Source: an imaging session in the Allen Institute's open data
# Inhibitory cells in visual cortex keep reporting a pattern that does not move

A pattern that sits unchanged in front of an animal might be expected to vanish from its visual cortex. In the inhibitory neurons of this mouse it did not. Half a minute after a striped pattern appeared, they still reported which way the stripes ran. They also separated patterns that differed only by a half turn, which suggests that they report where the light and dark bars lie. For vertical stripes this finer signal was stable while the mouse ran but kept rewriting itself at rest, as it would if the resting eyes wandered sideways.

The mouse added an experiment of its own. After 40 minutes of working for water it quit, from one trial to the next. Its inhibitory cells went on announcing changes on the screen, and it still braked for all ten that came while it was running.

## The circuit and the task

Inhibitory neurons are a minority in the cortex, but they control when and how strongly their excitatory neighbours fire. Parvalbumin cells mainly inhibit cell bodies, and somatostatin cells mainly inhibit dendrites. VIP cells, which are common in the upper layers, inhibit somatostatin cells. Layer 1, just under the surface, has further types that act on the tips of dendrites. All of these release GABA, and in this four-month-old male all were targeted with the calcium indicator jGCaMP8s. The recording does not say which cell belongs to which class.

The 316 cells described here lay in a patch of primary visual cortex 400 µm wide. They were imaged about 11 times a second at eight depths between 42 and 306 µm, from layer 1 to roughly the border of layer 4. Activity is given as the change in fluorescence relative to a cell's baseline (% ΔF/F), which compares only roughly across depths.

The mouse was at an early stage of learning a change-detection task, with its head fixed and a disc to run on. A stationary grating stayed on the screen and now and then turned by 90 degrees. A prompt lick earned water, and an early lick postponed the change. There were 193 changes, typically 12 seconds apart. The grating took four angles, so there were two horizontal versions and two vertical ones, each a half turn from its twin. Horizontal and vertical here follow the usual display convention for those angles.

The mouse had learned to respond but not to wait. In the first 40 minutes it answered 85 of 87 changes, with a median delay of 0.31 seconds, yet it cut 91% of its trials short by licking early. Guessing at its usual rate would have caught only about 46% of the changes. Its impatience kept some gratings on the screen for a long time, in one case 102 seconds.

## The signal for a standing grating persists

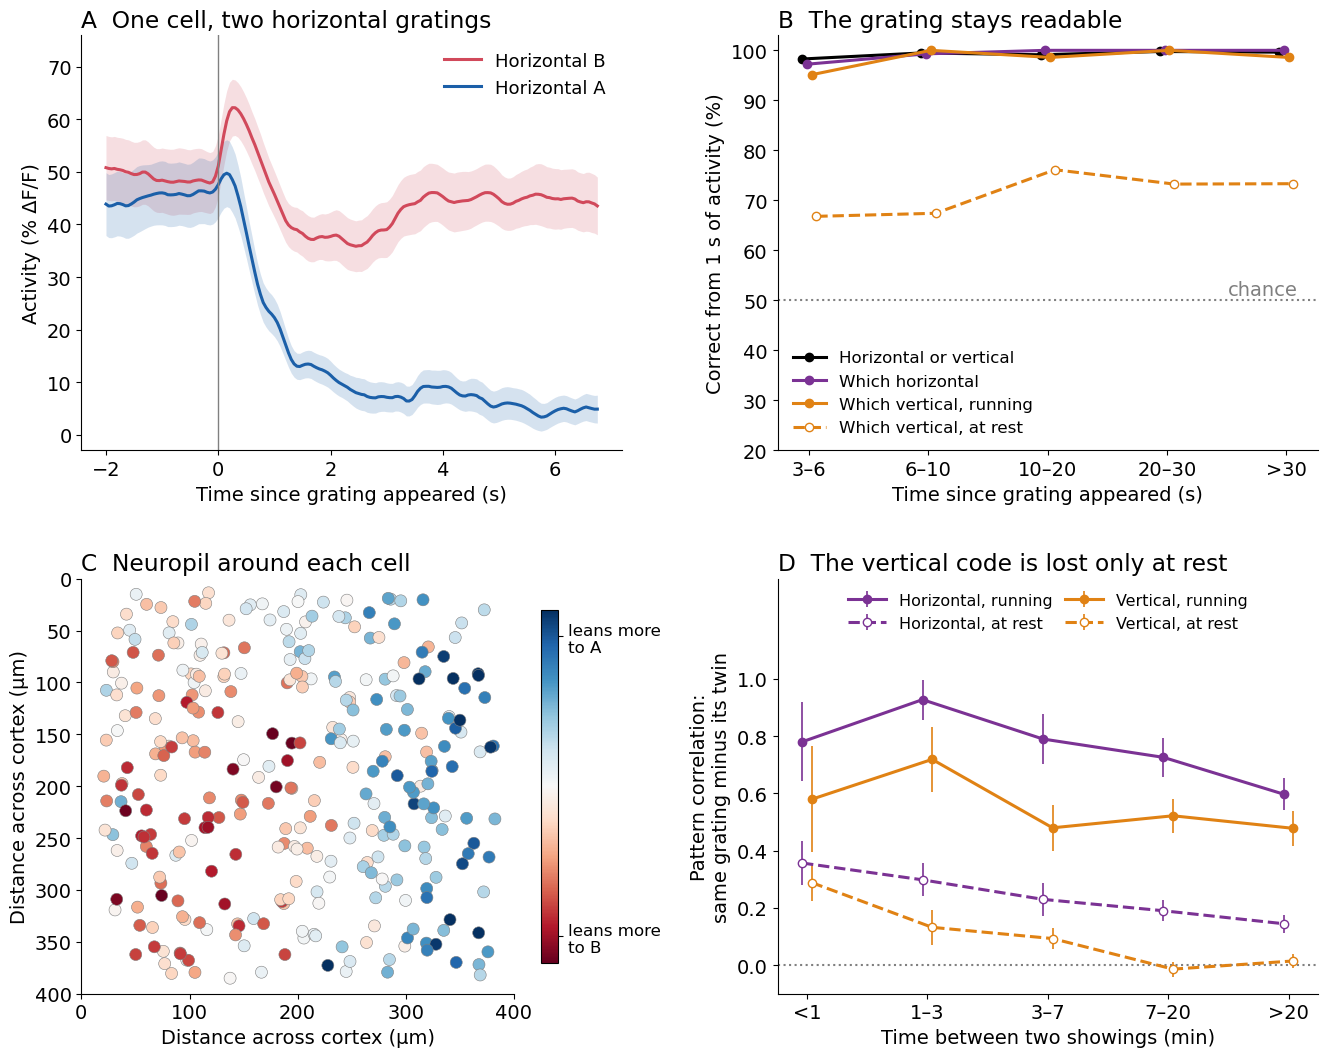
From three seconds after a change onward, 150 cells (47%) held different levels of activity for horizontal and vertical stripes, after allowing for running, licking and slow drift. Of these, 86 preferred horizontal and 64 vertical, and they occurred at every depth. The typical difference was modest, about 5% ΔF/F.

Together the cells were almost unambiguous. One second of their activity identified the orientation 99% of the time, in stretches of the session not used to learn the pattern; shuffled labels gave 49%. Accuracy was still 99% for gratings more than 30 seconds old (panel B). At rest the signal was as large at 20–30 seconds as at 6–10 seconds, while during running it shrank by about a quarter.

The animal's state set the size of this signal more than its content. Running nearly doubled it. In the last third of the session, when the mouse mostly rested, it was about half its earlier size, but the selective cells kept their preferences (correlation 0.83 between the two periods).

The likely source is continuing excitation from nearby cells tuned to the grating on the screen. Small eye movements may help by refreshing the retinal image. Whatever sustains it, inhibitory activity in this patch remains specific to the scene long after the scene has stopped being news.

## The cells seem to report where the bars are

A cell that cared only about orientation would treat the two horizontal gratings alike. Yet 165 cells (52%) told them apart, at least as many as told horizontal from vertical. They split evenly, 85 favouring one twin and 80 the other, with a typical difference of 7% ΔF/F. Panel A shows one of the strongest: one horizontal grating left it active and the other turned it down. The population identified the twin correctly 99% of the time. Even the orientation signal was tied to particular gratings: the pattern that separated one horizontal from one vertical grating sorted their twins little better than chance (49–56%).

A half turn leaves a grating's orientation alone but can move its bars, putting dark where light was. If that is what the cells detect, their preference should vary across the cortex, because neighbouring places in cortex view neighbouring places on the screen.

It did. The neuropil, the mesh of inhibitory axons and dendrites between the cell bodies, shifted its preference smoothly from one twin towards the other across the patch (panel C, shown relative to the average at each depth; correlation with position 0.73). The slope ran the same way at seven depths and was missing only in layer 1. Cell bodies followed it loosely (correlation 0.25). Among selective cells, 76% favoured the first twin in the third of the patch at one end, against 37% at the other end. Their selectivity was not simply light spilling in from the neuropil, since 161 cells remained selective when that signal was subtracted in full.

Inhibitory cells are often described as broad averagers of local activity. These results fit that view if the averaging is local enough to preserve the difference between a light bar and a dark one. The mixture of opposite preferences among neighbours suggests that each cell also has its own bias in the inputs it collects. Bar position is an inference here, because the displayed images were not available.

## For vertical bars the code holds during running and wanders at rest

While the mouse ran, the cells separated the vertical twins almost perfectly. About a third of them told the two apart, and the population was right 99% of the time (panel B). The code also lasted: the pattern from the first 15 minutes identified the twin without error in runs after minute 25.

At rest the two orientations parted ways. The population still identified the horizontal twin 99% of the time, but the vertical twin only 71%, and just 2% of cells kept a consistent preference between the vertical pair.

Over short intervals, however, the resting cells distinguished vertical twins nearly as well as horizontal ones (panel D). Two showings of the same grating produced more similar patterns of activity than a grating and its twin did. For resting showings less than a minute apart, this advantage in correlation was 0.29 for the vertical pair and 0.36 for the horizontal pair. For showings more than seven minutes apart it was zero and 0.17, whereas during running it was still 0.50 and 0.66. After the mouse quit, the vertical code even tended to reverse: at rest, the pattern from running picked the wrong twin 69% of the time. Yet it was right 95% of the time on five late showings when the mouse ran, so drift of the microscope cannot easily be the cause.

The eyes offer a simple explanation. Head-fixed mice make mainly horizontal eye movements, averaging 10–20 degrees (reviewed by Meyer and colleagues, 2020). A sideways shift slides a horizontal bar along itself and changes little on the retina. The same shift can replace a light vertical bar with a dark one. If the eyes return to one position during running and stray from it at rest, cells that faithfully report the retinal image would behave as these did.

This remains a hypothesis, because no eye or pupil measurements were available. One result also fails to support it: variability from showing to showing at rest was no greater for vertical gratings than for horizontal ones, although wandering eyes should have added some.

## A change excites mainly the deeper cells

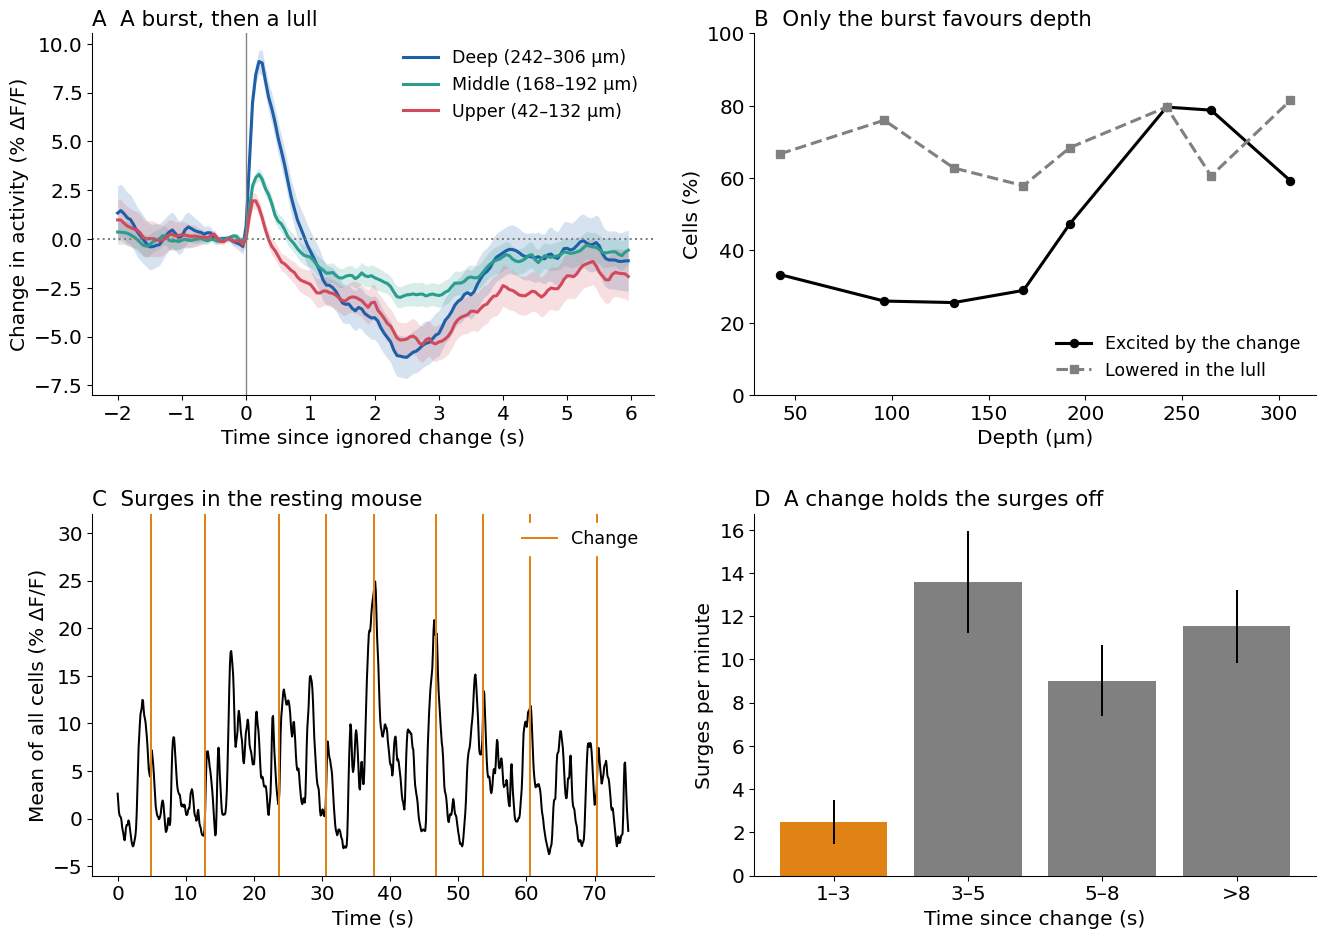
The cleanest view of the response to a change comes from 73 late trials on which the mouse stood still, did not lick and received no water. Activity rose within a tenth of a second and peaked at about 0.2 seconds. This burst excited 149 cells (47%), while 26 were suppressed. Sham changes, on which the screen stayed the same, moved no cell reliably.

The burst depended steeply on depth (panels A and B). It excited 75% of the cells at 242–306 µm but 28% of those at 42–132 µm, and its average peak was 9% ΔF/F in the deep group against 2% in the upper group. Subtracting the neuropil in full lowered the fractions to 51% and 12% but kept the gradient. The upper response was also briefer: in the first 0.3 seconds alone, 83% of deep and 44% of upper cells were excited. The burst was largest at 265 µm, where it reached 14% and had halved by 0.7 seconds. At 306 µm it was smaller and had halved by 0.35 seconds.

A changing mixture of cell types would explain this. Large, high-contrast gratings are known to drive somatostatin cells and to suppress many VIP cells (Millman and colleagues, 2020), and deeper cells lie closer to the input from the thalamus. The long burst at 265 µm might come from somatostatin cells and the brief one below it from parvalbumin cells, but that is a guess. The upper cells were far from blind: on their own they identified the standing orientation 94% of the time.

## After the burst, spontaneous surges pause

In the resting mouse the inhibitory population was restless. About 11 times a minute it surged as a whole, typically by 11% ΔF/F and for about 1.5 seconds (panel C). That is more than twice its average response to a change on the screen. Pairs of cells were much more correlated at rest than during running (median 0.31 against 0.09). The surges came irregularly. Only 22% coincided with twitches of the disc, against 18% by chance, although the largest surges did so about twice as often.

Between one and three seconds after a change, surges fell to 2.5 per minute, a rate that none of several hundred time-shifted comparisons reached (panel D). The population sank into a lull that was deepest at 2.4 seconds and largely over by four. In all, 220 cells (70%) fell below their level before the change, by an average across the population of 4% ΔF/F. That starting level happened to be somewhat high; measured against the surrounding rest, the lull was 2.5% and involved 133 cells. Unlike the burst, it took in a similar share of cells at all depths, and it remained on trials with no detectable movement of the disc.

The pause was not special to visual changes. Spontaneous surges were followed by a similar gap, with only about 4 surges per minute one to three seconds later. A change may simply set off the recovery period that follows any surge.

On average, then, a visual change gave less than a second of extra inhibitory activity and about three seconds of reduced activity. This need not mean that excitatory cells were released. Cortical excitation and inhibition are tightly coupled through recurrent connections (Sanzeni and colleagues, 2020), so both may have fallen together. The surges and the lull could also follow arousal or movements of the face and whiskers, which the disc would not register.

## The mouse quits, but the burst and the brake remain

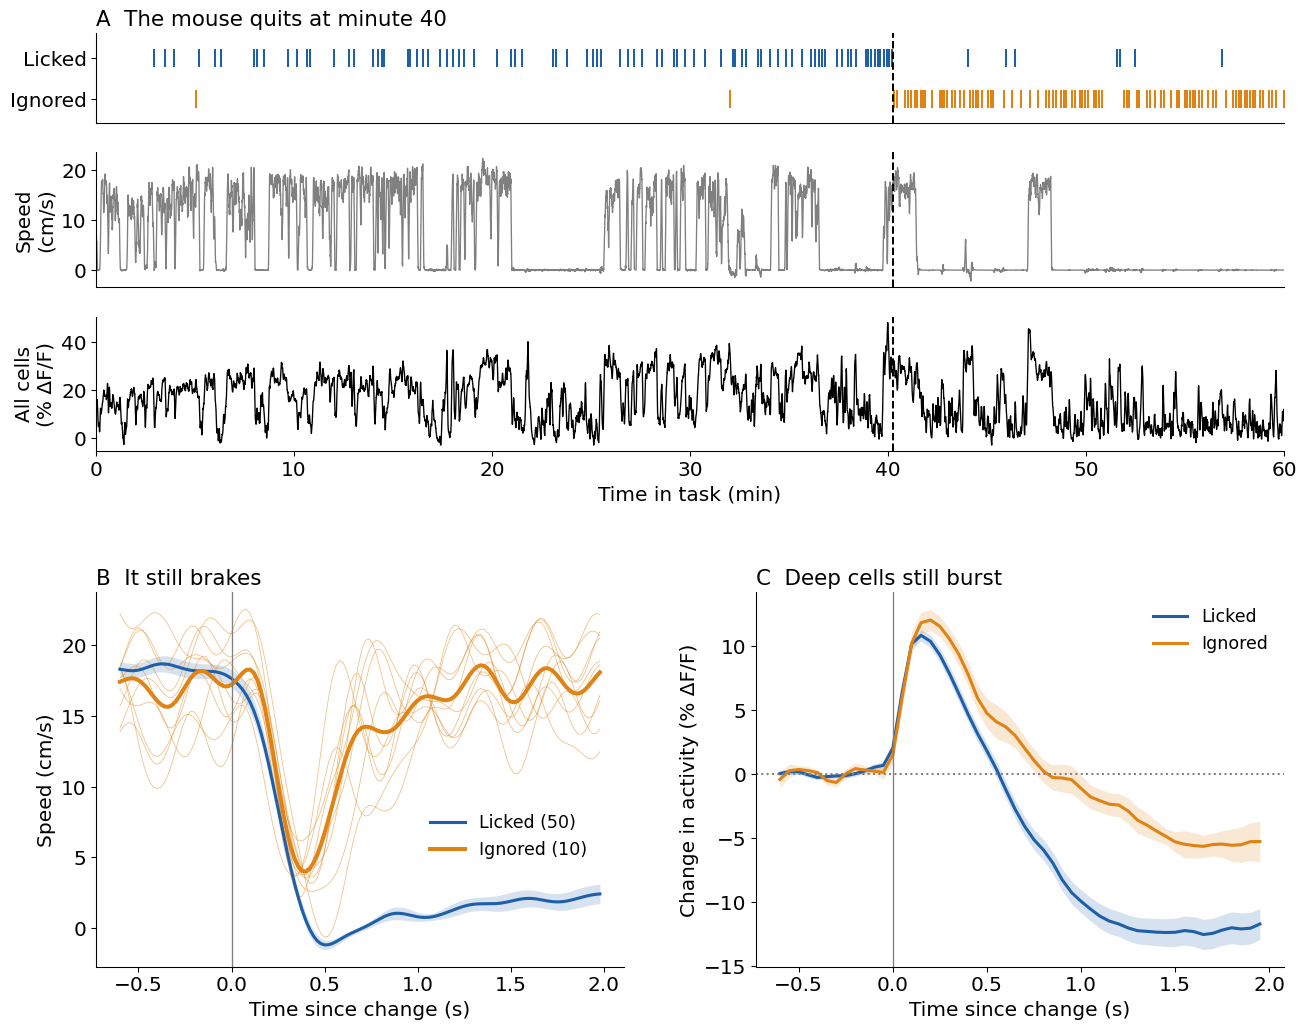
At minute 40, after nearly 0.9 ml of water, the mouse stopped working. It answered only 7 of the remaining 95 changes (panel A). Satiety is the likely reason: its last four rewards before quitting drew 2 to 9 licks each, against a usual 18, and four of six later free drops drew no lick within three seconds.

The inhibitory population did not switch off with the decision. The mouse happened to keep running for another 70 seconds, and the cells averaged 28% ΔF/F over that time, somewhat below the 36% of the preceding half minute. They dropped to 10% only when the running ended.

Ten of the ignored changes arrived while the mouse was running, and it braked on all ten (panel B). Its speed fell from 17 to about 3 cm/s, then recovered in about a second, without a lick. Comparable slowing followed only about one in ten other moments in the same runs. Speed had halved by 0.27 seconds, almost the same as the 0.25 seconds on rewarded trials. The deep cells' burst over the first 0.2 seconds was also the same, 9.3% ΔF/F on these ignored changes and 9.1% on 50 rewarded ones (panel C). At standstill the match was less exact, with the burst about a quarter smaller on ignored changes (6.4% against 8.8%).

On the running trials, at least, the mouse's failures were not failures to see. The signal reached the cortex and the legs, and only the lick was missing. Sudden light is known to cause a brief, innate arrest of running that depends on the superior colliculus (Visser and colleagues, 2024). The braking could be that reflex, or it could be a learned first step of the response that outlasts thirst. Ten trials from two runs cannot separate these, nor show that the cortical burst causes the braking.

## The cells rise before a lick, but only from rest

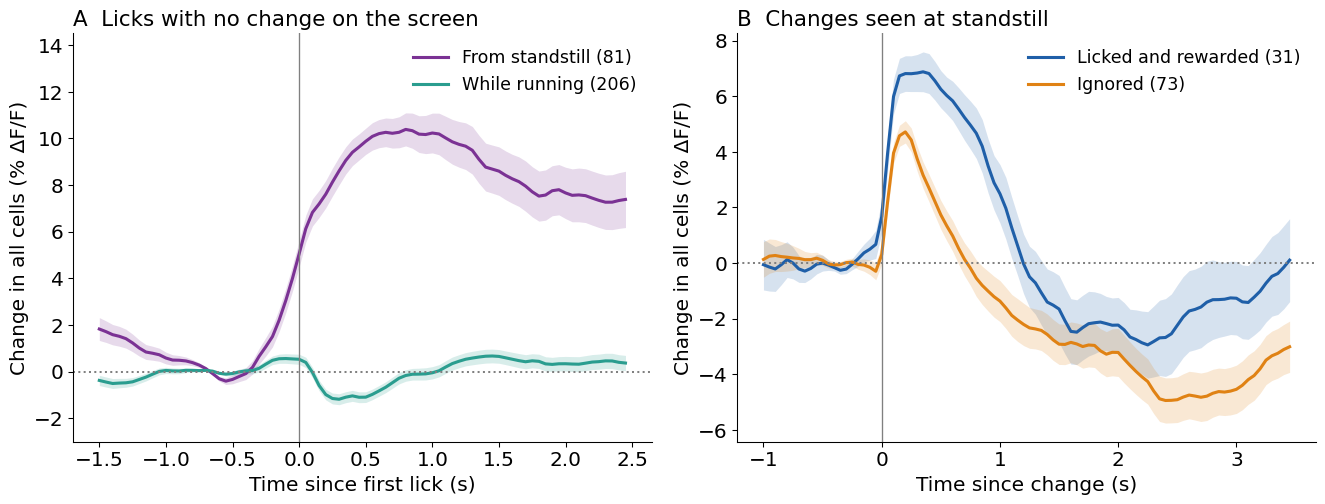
Running raised activity in 266 cells (84%) and lowered it in only 11. The median cell gained 10% ΔF/F, and gains appeared at every depth. This agrees with earlier work showing that running recruits all three main inhibitory classes when a visual stimulus is present (Pakan and colleagues, 2016).

The mouse's many premature licks show what the cells do when it acts without a cue. Before 81 bouts of licking begun from standstill, the population started to rise about 0.3 seconds ahead of the first contact with the spout (panel A). By that contact 108 cells were already up, and within the next second 287 (91%) were. The average rise, nearly 10% ΔF/F, was twice the peak response to an ignored change. The disc began to twitch about 0.2 seconds before the lick, so the early rise may simply accompany the start of a body movement. It is weak evidence of planning.

The tongue itself was probably not the cause. Before 206 bouts begun while running, the population rose by only 0.5%, and afterwards it dipped slightly. The cells were already highly active then, however, and the mouse braked from 18 to 7 cm/s to lick, which could hide a rise. Drinking gives a second test. Two seconds after a rewarded change at standstill, at more than five licks a second, the population sat about 2% below its starting level, much as in the lull after an ignored change (panel B). Rewarded changes did produce a longer response than ignored ones, but the rise that comes with starting to move is large enough to account for that without a separate reward signal.

The cells therefore seem to mark the passage from rest to action, a step that a running mouse has already taken. Acetylcholine is a plausible carrier, since cholinergic axons in visual cortex signal locomotion in a nearly on-or-off way (Yogesh and Keller, 2024). The uncued licks of the running mouse also came without the deep burst, so these cells gave no sign of having mistaken a steady screen for a changing one.

## Few cells are left out

Only 13 cells (4%) showed no response to a change, no lull and no preference among the gratings. Twelve of those followed running or licking. The lull need not be visual, and without it the share left out rises to 16%; cells too dim to be outlined are missing from both counts. Lasting preferences among the gratings involved about 70% of the cells, more than the burst did.

In this one mouse, on one day, the inhibitory population carried three things at once: a shared level that followed the animal's movement, a brief and mostly deep announcement that the screen had changed, and a lasting pattern that identified the grating on it. Whether further training reshapes any of them is a question for later sessions.

